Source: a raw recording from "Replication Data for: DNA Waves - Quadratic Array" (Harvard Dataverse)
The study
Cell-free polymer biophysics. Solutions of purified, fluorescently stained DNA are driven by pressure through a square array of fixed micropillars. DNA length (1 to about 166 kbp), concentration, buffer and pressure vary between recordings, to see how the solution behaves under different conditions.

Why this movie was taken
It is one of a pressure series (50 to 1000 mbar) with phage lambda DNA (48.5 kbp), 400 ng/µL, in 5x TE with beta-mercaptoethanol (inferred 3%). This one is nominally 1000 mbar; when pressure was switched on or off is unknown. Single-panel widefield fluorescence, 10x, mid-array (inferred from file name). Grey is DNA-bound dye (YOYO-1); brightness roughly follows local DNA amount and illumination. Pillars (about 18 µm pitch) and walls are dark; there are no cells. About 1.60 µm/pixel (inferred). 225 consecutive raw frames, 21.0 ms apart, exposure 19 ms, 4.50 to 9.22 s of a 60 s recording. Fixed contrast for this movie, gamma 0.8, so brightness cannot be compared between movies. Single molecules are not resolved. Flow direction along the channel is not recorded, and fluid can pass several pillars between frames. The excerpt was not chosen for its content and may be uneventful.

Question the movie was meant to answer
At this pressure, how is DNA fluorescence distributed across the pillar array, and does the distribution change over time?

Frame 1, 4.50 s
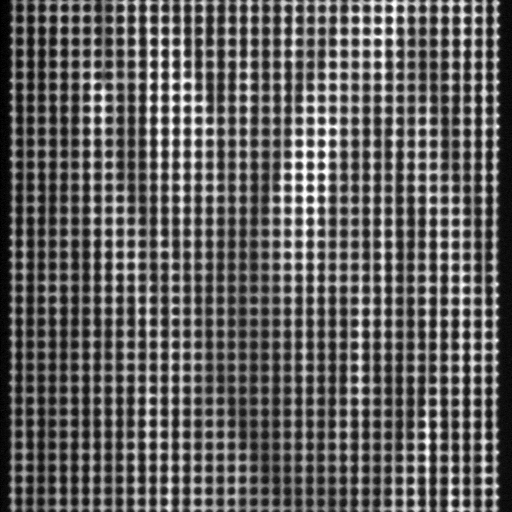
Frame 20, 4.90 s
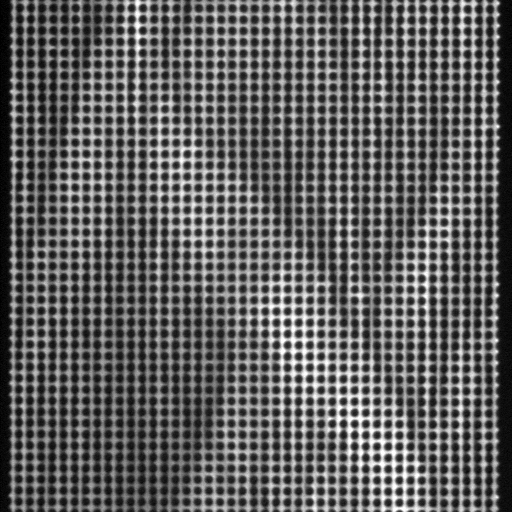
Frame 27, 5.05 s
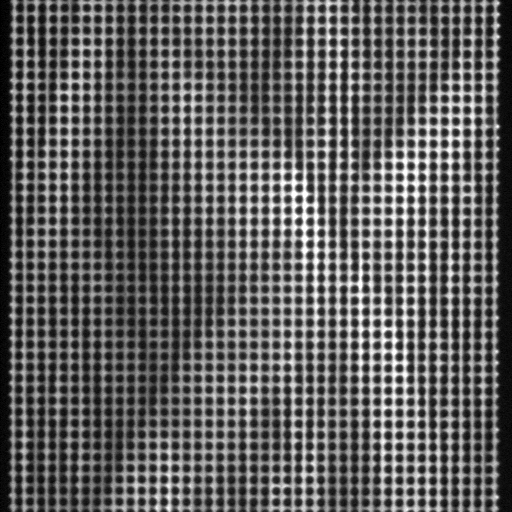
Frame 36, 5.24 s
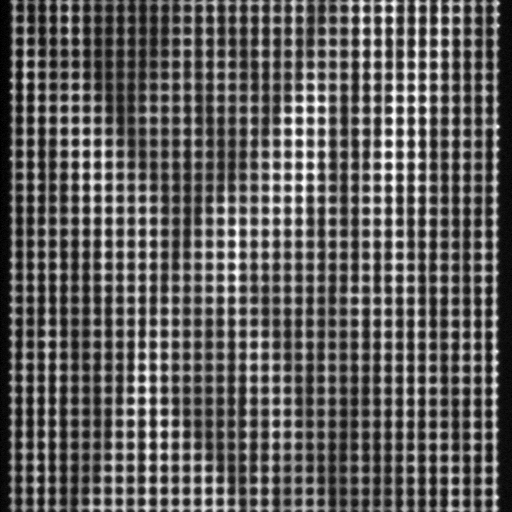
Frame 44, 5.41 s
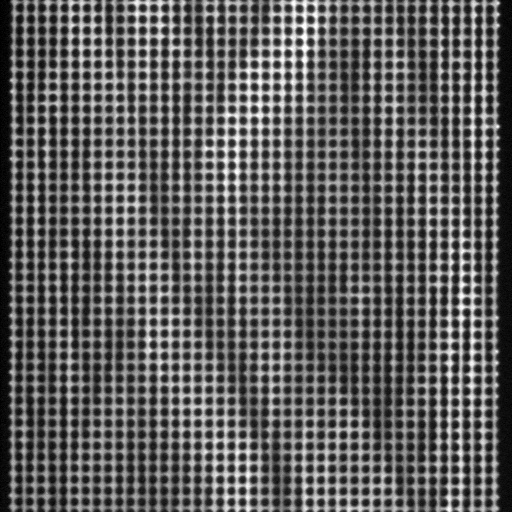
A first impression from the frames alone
The same lane at the same rows repeatedly holds a DNA-rich streak or a stalled aggregate while the wave passes. Seen in frames: a thin DNA-rich streak stays in this lane from 4.50 to 4.75 s. The first aggregate creeps in the same lane from about 5.85 to 6.27 s, and its thread lies there at 6.10 s. Another speck sits within a few rows at 6.86 s. Bright streaks return in what looks like the same lane and overlapping rows at 8.27, 8.55 and 9.07-9.09 s. The notes treat these as separate events and argue that the V position has no fixed seed. Inference: the large pattern may lack a fixed seed while a local fixed feature still exists, such as a damaged pillar, a fouled gap or a strand hooked on a pillar, that repeatedly catches DNA or diverts it along one lane. Smooth illumination would not pick out one lane. Chance remains possible because dense bands often cross this side and many lanes become bright.

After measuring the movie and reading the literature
One faulty gap keeps DNA piled up behind it
In a regular forest of tiny pillars, one gap is always darker than the rest, and in the two fastest-driven of four recordings the DNA solution is clearly denser in the lane leading to that gap, even as large DNA waves sweep past.

What could not be tested comes first. Flow was not reversed, the gap was not seen at high magnification, and there is only one fault of this severity, seen in four recordings. The cause below is therefore inferred.

What is seen is firm. On a lattice that does not move, the streaks the first reader noticed do share one lane. At 9 of 11 named frames tested it is the brightest of 36 lanes relative to its neighbours, and it exceeds them by 30% in 52 of 225 frames, against at most 9 for the others at those rows. It is a standing feature: lower rows exceed upper rows by 0.198 (95% interval 0.165-0.242; next lane 0.060), in 193 of 225 frames, and it stays first when all named episodes are removed.

At its upper end, the gap between two pillars holds a dark spot, the most extreme of 1806 sites in 4 of 4 in-register movies. The DNA-rich lane is strong in 2 of 4 (1000 and 400 mbar), weak at 100 mbar and not distinct at 150 mbar.

Could processing have made it? Gamma, display floor and saturation do not; camera dirt is unlikely, since another array imaged with the same pixels shows no comparable spot. Averaging paired frames affects only the 100 and 50 mbar movies. The short excerpts do limit what is known about persistence, and inlet stripes blur the low-pressure measurements.

The best account is a fabrication flaw or stuck debris partly blocking one lane, with DNA building up behind it. Everything moves up the image, so the DNA-rich stretch is probably upstream. Several results do not help. At 1000 mbar the lane is slow above the gap as well as below it. At 100 mbar there is no slowing. The step does not rise in order with pressure. Ten milder dark spots have no plume, though they are too mild to be a fair test. Aggregates are not specially caught: one passed through the gap and slowed elsewhere too. Whether the fault influences the large V waves is open, because the test could not reliably detect a planted case.

The source paper was not available. The nearest paper opened, PMC10893274, reports persistent, place-specific flow states in deliberately disordered arrays, with DNA-poor stagnant zones. What remains new is modest: one gap fault in an ordered array with a long DNA-rich lane behind it. Imaging the gap closely and reversing the flow would decide it: the lane should switch sides.

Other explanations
1. Chance recurrence of bright bands: about 1%. Rank 1 after removing all named episodes, recurs at 400 mbar in 225 of 225 frames.

2. Illumination, camera dirt, deeper channel or display processing: about 4% for the plume. It is one lane wide and changes with recording. The result holds linearised, with the pillar floor subtracted (0.224) and on raw gamma values (0.156); 0.95% of plume pixels are saturated, which could only reduce the excess. The 50 mbar movie has 0.97-0.98 of its surroundings at those camera pixels, against 0.77-0.85 for the dark spot. The dark spot itself, with a bright patch beside it, could be refraction by debris rather than missing fluid; that would still be a fixed object.

3. Strands hooked at the fault and trailing downstream, flow running down: about 10%. Gives an edge and a tail, but all patterns and aggregates would have to move against the flow.

4. Inlet-derived DNA-rich stripe in this lane: about 5%. Stripes dominate at 100 and 150 mbar but run the full field; they also make the low-pressure plume hard to measure.

5. A fault that has the local enrichment without obstructing flow (for example a sticky surface): about 15%, not separable here.

6. The fault seeds or pins the V waves: cannot tell. V-apex candidates within 3 cells of the site: 26 of 430, 93rd percentile of sites; but a planted pinned apex reached only the 83rd percentile, so the test lacks power.

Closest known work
Nearest opened: PMC10893274, Geometry-Dependent Elastic Flow Dynamics in Micropillar Arrays (passages around search words). Same: lambda DNA at 400 ug/mL, same group; in a deliberately disordered array, stable and fluctuating regions depend on local pillar arrangement, seem to last indefinitely and return to the same places after pressure cycling; DNA blobs grow upstream of pillars and are shed. Differs: whole-array disorder, and stagnant zones there are low in DNA. Left as new: one faulty gap in an otherwise ordered array with a DNA-rich lane for about 20 pillar rows (about 350 um) behind it.

PMC10603618 (passages): pillar symmetry controls the waves; dead zones form upstream of pillars. No single defect.

PMC9611613 (passages): same group's DNA sorting arrays; clogging only as a practical risk.

PMC7925673 (abstract opening only, not opened): modelling of clogging in pillar-array flow distributors; no polymer plume.

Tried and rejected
- Gap test sampled exactly at the pillar row missed this site (z +1.5 in the main movie; rank 829 of 1806 at offset 0). The 0.25-row offset was chosen after seeing the residual map; it then ranked 1 in all four movies.
- Generality: ten milder dark spots, no comparable plume; (21,33) has the opposite sign (-0.081, -0.055).
- Sliding step map: this site is rank 5 and 3 of 972 at 1000 and 400 mbar because neighbouring rows of the same lane score higher; rank 96 at 150 mbar, rank 1 at 100.
- Periodicity: autocorrelation peaks 0.18 or less at 1000 mbar; 0.30 at 11 frames at 400. Not claimed.
- Excess vs surroundings, r = -0.60: biased by the shared denominator; replaced by slope.
- V-wave pinning: inconclusive, planted control weak. My earlier wording that the waves pass 'without pinning' is withdrawn.
- Special aggregate capture: rejected.

